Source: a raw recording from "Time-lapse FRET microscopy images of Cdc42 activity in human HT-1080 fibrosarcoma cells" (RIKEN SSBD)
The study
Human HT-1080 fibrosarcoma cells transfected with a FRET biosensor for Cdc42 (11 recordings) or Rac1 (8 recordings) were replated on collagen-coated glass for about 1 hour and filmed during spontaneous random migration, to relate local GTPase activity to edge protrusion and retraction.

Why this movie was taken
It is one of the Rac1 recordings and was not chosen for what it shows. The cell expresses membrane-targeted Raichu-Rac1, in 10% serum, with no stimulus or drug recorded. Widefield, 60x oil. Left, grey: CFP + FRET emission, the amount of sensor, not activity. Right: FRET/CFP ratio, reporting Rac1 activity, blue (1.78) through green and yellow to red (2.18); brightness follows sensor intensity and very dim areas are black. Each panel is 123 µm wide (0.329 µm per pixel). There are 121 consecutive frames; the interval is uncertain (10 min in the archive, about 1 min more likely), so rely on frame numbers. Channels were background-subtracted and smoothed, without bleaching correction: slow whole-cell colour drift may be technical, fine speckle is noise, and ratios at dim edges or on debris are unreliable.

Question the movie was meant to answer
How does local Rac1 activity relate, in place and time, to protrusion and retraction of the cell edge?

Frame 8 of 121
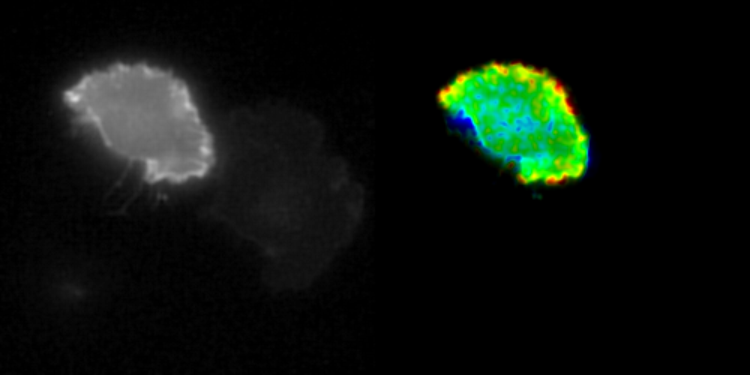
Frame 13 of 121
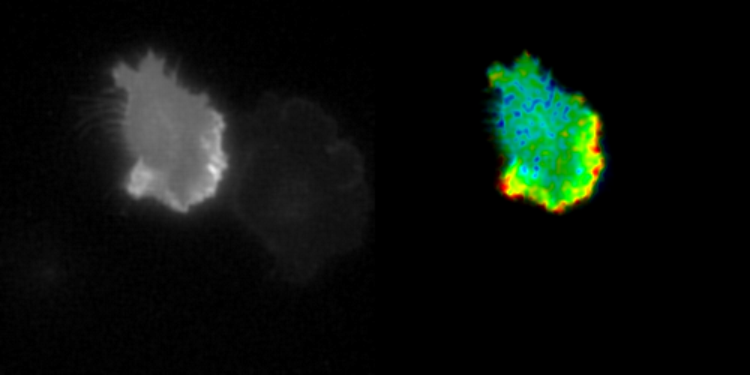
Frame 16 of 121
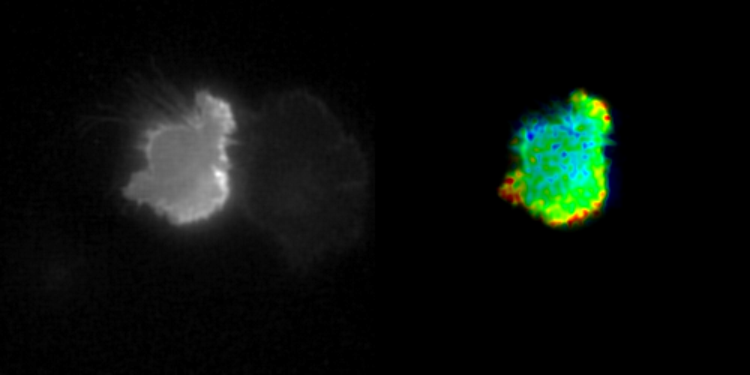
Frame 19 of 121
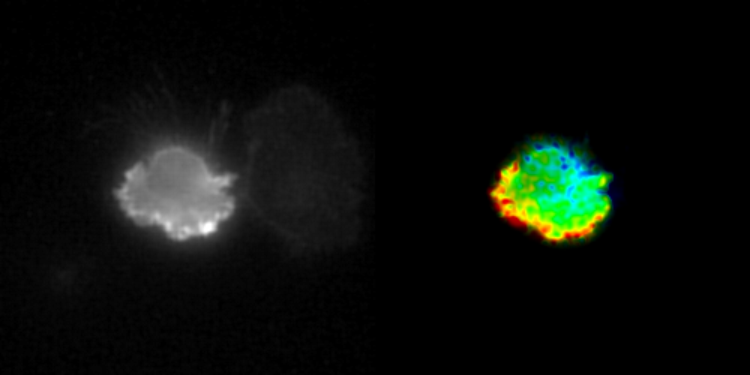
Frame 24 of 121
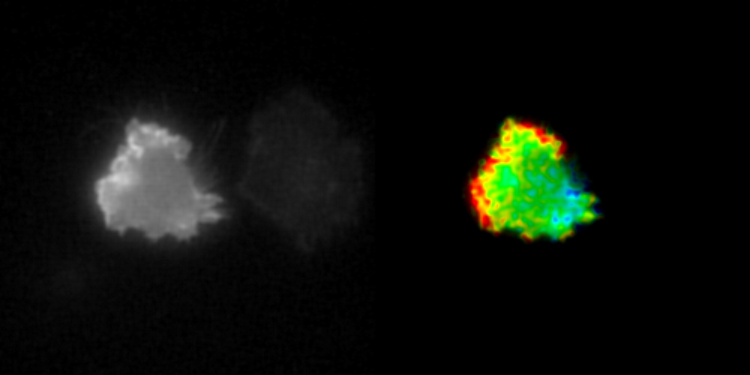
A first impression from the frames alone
The Rac1 front may circulate around the cell margin, about one turn in one sense, then one turn in the other. Seen: the notes describe separate turns, but in sequence the active band seems to travel. From frame 8 to about 24-25 it passes from the original front, along the neighbour-facing side, across the old rear and up the far flank (clockwise as displayed). At frames 25-29 it jumps roughly to the opposite pole. Over frames 29, 31, 33, 35, 38, 42 and 45 it passes through successive sectors in the opposite sense, for nearly a full turn, and frames 38-44 show continuous sliding. After frame 49 the order breaks into opposed lobes. Established: lateral actin and Rho-GTPase waves occur in excitable cortices. Inference: some 'reversals' may be phases of a rotating wave, with gain at one end of the band and loss at the other, mixed with true pole-to-pole jumps. This would offer a rule for where the next front forms, which is unexplained here. Several lobes often coexist, so the apparent rotation could be chance.

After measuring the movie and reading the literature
Active front circles the cell edge both ways
In one wandering cancer cell, the zone of high Rac1 activity and outward growth slid most of the way round the cell edge in one direction and then a full turn in the other, with Rac1 trailing the advancing edge by about two frames.

What fails first: that the cell turns once and then turns back as a rule is not supported. Opposite turns in succession are common in direction-free surrogates (p=0.25-0.49), and they were seen in 1 of 4 cells. Rotation of the first Fourier mode alone also fails a phase-randomised test.

What is seen is narrower and solid. In this cell the Rac1-rich band slides clockwise by about 300 degrees over frames 4-24 and counter-clockwise by a full turn over frames 28-45. The result survives changes of mask, centre and depth, and a tracked arc-length coordinate. The band slides rather than blinking on elsewhere: clockwise in 18 of 19 early frames, counter-clockwise in 21 of 21 later ones. Such sustained sliding is rare in surrogates (p=0.006), and jump-free rotation is moderately rare (p=0.033). Between the legs there is no clean jump: the cell holds three lobes, then collapses. A true pole switch follows at frames 47-48.

Of 3 other Rac1 cells, one made a comparable clockwise sweep, weaker and near a bright ratio artefact; one mostly switched lobes; one kept a single front.

The interpretation changes. Protrusion and cell movement rotate with Rac1, and Rac1 trails protrusion by about two frames here. Rac1 trails clearly in 2 of 4 cells, weakly in one, and cannot be judged in one. The best reading is a laterally travelling protrusion followed by Rac1, not a Rac1 wave driving the edge. Mechanism, excitability and the choice of sense are untested: nothing was perturbed.

Could processing produce it? Smoothing and hue display cannot create opposite, steady displacements. Sequential channel exposure can tint fast edges, as in frame 15, but rotation persists 3-7 um inside the edge. Angular averaging hides lobes, so the phase is unreliable at frames 26-28. The episode was picked because it looked striking; surrogates took the maximum over the movie, but several statistics were tried without correction. Some body turning in the clockwise leg is possible (texture -114 degrees, weak match). Neighbour overlap spoils frames after 50.

The nearest opened paper, PMC4669460, already reports protrusion before Rac1 and lateral wave-like protrusion in randomly moving cells, with a symmetric response function. What remains new is modest: handed, near-complete circuits of the Rac1 band in a single cell. Peripheral waves are known for Ras and PIP3 in Dictyostelium. The reset idea rests on one event; the remaining recordings would be needed to test it.

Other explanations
1. Tail of a random but correlated reorienting process: about 20% for the turns themselves, and the default for the reversal of sense (adjacent opposite turns p=0.25-0.49; first-mode surrogates p=0.15-0.41). Against: frame-by-frame sliding p=0.006.
2. Autonomous Rac1 wave leading the edge: about 7%; Rac1 trails protrusion, but sampling is coarse and feedback is not excluded.
3. Neighbour contact steering the front: about 4% as main cause; neighbour at about -32 to +35 deg and the front crosses that sector in both senses. The abrupt loss at 34-35 could be contact or contamination.
4. Sequential CFP/FRET exposure raising ratio at advancing edges: about 2% as sole cause; rotation persists 3-7 um inside and Rac1 lags protrusion rather than coinciding. A halo of this type is visible in frame 15.
5. Rigid spin of cell or stage: about 2%. Interior texture shift sums to -114 deg over frames 4-24 and 0 deg over 28-45, with weak matching (median correlation 0.41). Some body turning in the clockwise leg is therefore not excluded, but it is too small for -308 deg and absent from the other leg; the neighbour does not spin and the centroid path is 47 and 53 um.

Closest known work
Nearest: PMC4669460 (opened): same cells and sensor; lateral wave-like protrusion and protrusion before Rac1. What is left: single-cell, handed circuits of the Rac1 band itself, quantified frame by frame.
PMC6432713 (opened): Ras-GTP/PIP3 waves travel along the cell periphery in Dictyostelium with latrunculin and caffeine; other GTPase, no protrusion.
PMC3305346 (opened): shape waves and tilted protrusion streaks in Dictyostelium, no GTPase; it cites Dobereiner 2006, 'Lateral Membrane Waves Constitute a Universal Dynamic Pattern of Motile Cells' (title only seen).
PMC6705860 (opened): peripheral ruffles said to travel around the cell periphery, linked to microglial turns; seconds-scale, no Rac1.
PMC7929972 (opened): GTPase models, spiral waves by title; theory.
PMC7380942 (opened, passages; abstract): propagating Rho/Rac1 waves between front and rear. 
Abstracts only: PMC4766498, PMC8942371, PMC10724141, PMC6799977.

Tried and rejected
Reversal of sense as a rule: adjacent opposite turns p=0.25-0.49. First-mode rotation total: p=0.15-0.41. Channel misregistration: deep rings rotate too. Centroid or mask dependence. Pure switching patches. Rigid spin: -114 and 0 deg, weak correlation. Frames after 50 for the claim: neighbour contamination. Cell04's -650 deg unwrapped drift: not jump-free, not above surrogates. Edge-change kymograph: significant at lag 3 (p=0.01) but not at lags 1 or 8 (p=0.25, 0.70), so the independent evidence from protrusion is weaker than from Rac1. Sensor amount also rotates: -318 deg, then a setting-dependent 114-503 deg; ratio should cancel amount, but rim brightness and front are not independent. A published 'rotating lamellipodium' report was searched for and not found.

